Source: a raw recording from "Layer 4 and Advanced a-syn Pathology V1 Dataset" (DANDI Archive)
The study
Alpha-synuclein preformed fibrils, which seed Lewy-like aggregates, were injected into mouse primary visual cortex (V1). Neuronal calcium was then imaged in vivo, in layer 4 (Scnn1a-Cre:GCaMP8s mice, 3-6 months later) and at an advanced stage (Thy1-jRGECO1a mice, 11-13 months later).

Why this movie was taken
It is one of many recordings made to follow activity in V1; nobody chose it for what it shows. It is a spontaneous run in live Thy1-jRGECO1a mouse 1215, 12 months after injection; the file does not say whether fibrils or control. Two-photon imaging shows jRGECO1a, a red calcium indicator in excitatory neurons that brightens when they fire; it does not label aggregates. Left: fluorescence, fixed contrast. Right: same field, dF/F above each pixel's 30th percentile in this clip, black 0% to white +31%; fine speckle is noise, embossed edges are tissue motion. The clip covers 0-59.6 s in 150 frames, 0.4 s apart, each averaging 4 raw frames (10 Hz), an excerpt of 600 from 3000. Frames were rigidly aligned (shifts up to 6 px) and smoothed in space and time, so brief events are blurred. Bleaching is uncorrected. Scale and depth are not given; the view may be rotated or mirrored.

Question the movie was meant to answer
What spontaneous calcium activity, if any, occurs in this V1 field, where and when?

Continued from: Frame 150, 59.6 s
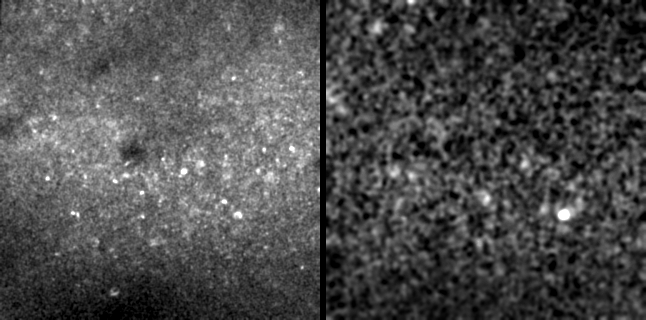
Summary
In these excitatory neurons, spikes admit calcium, jRGECO1a binds it and brightens, and pumps and buffers then clear it. Over 59.6 s, firing was probably sparse, as small cell bodies or dendritic segments took turns, and several fired repeatedly. The element well below the vessel was the most convincing, strong at 13.6-16.0, 21.6-22.0, 31.2-32.8, 49.6-52.4, 54.0-55.2 and 56.8-58.0 s. Its longer responses, about 2 s, suggest several spikes each. A nearer element below the vessel was raised at 0-2.8, 10.0-12.8, 28.0-28.4, 37.6-38.0 and 58.8-59.6 s. The compact element beside the brightest punctum fired at 0-0.8, 9.6-10.8, 30.0-31.6 and 36.8-37.6 s, and one beside the vessel at 7.6-9.2, 19.6-20.8 and 55.2-56.0 s. The strong element at 58.4-59.6 s was new. The closest approach to grouped activity, at 50.0 s, broke into staggered responses.

Diffuse signal rose and fell by several percent throughout. Tissue shifts were measurable at about 2-3.6, 10-11, 24.4-28 and 43.6 s, but most swings came without any change in puncta or vessel, so neuropil activity is the better reading for them.

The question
Partly answered. The movie supports sparse, mostly asynchronous, local calcium activity, with no convincing population-wide burst. The strongest elements lie around and below the vessel, and weaker ones are scattered farther away. The best evidence is the element well below the vessel, especially at 31.2-32.8, 50.0-52.0 and 56.8-58.0 s, when it stayed bright as surrounding tissue dimmed and nearby puncta held steady. The compact element is also good evidence, because it returned to one place while its neighbour did not change; the strong element at 58.4-59.6 s is clear but seen once. Spike counts, cell identity and the share of the diffuse signal that is neuropil calcium remain unresolved, and nothing here shows an effect of synuclein.

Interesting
1. The element well below the vessel responded repeatedly, with three bouts in the last 10 s. It could be a burst-prone neuron or an unusually active dendrite. I am confident that it recurs, but not of its cause. The full recording, faster volumetric imaging and targeted electrophysiology, compared between fibril and control mice, would test this.

2. Many puncta stay bright without matching dF/F. jRGECO1a is known to collect in LAMP-1-positive lysosomes, where it responds poorly (PMC4846379), and also does so in Thy1-jRGECO1a lines (PMC6181368); lipofuscin is another candidate. I am confident they are mostly steady, but their identity here is a guess. Spectral imaging, unlabelled littermates, and histology for LAMP1 and phospho-synuclein would separate these.

3. The diffuse swings probably carry neuropil activity. The bright puncta did not rise and fall in proportion, as a shared change in light or absorption would require, and the larger swings brought no greater change in puncta or vessel than quiet periods. The swings were sometimes uneven, as at 6.0, 20.0 and 58.8 s. I am moderately confident; out-of-focus light and small focus changes are not excluded, and a few dips, such as 24.0 s, may include a shared light change. Pupil and locomotion tracking, with a calcium-insensitive second fluorophore and depth correction, would test it.

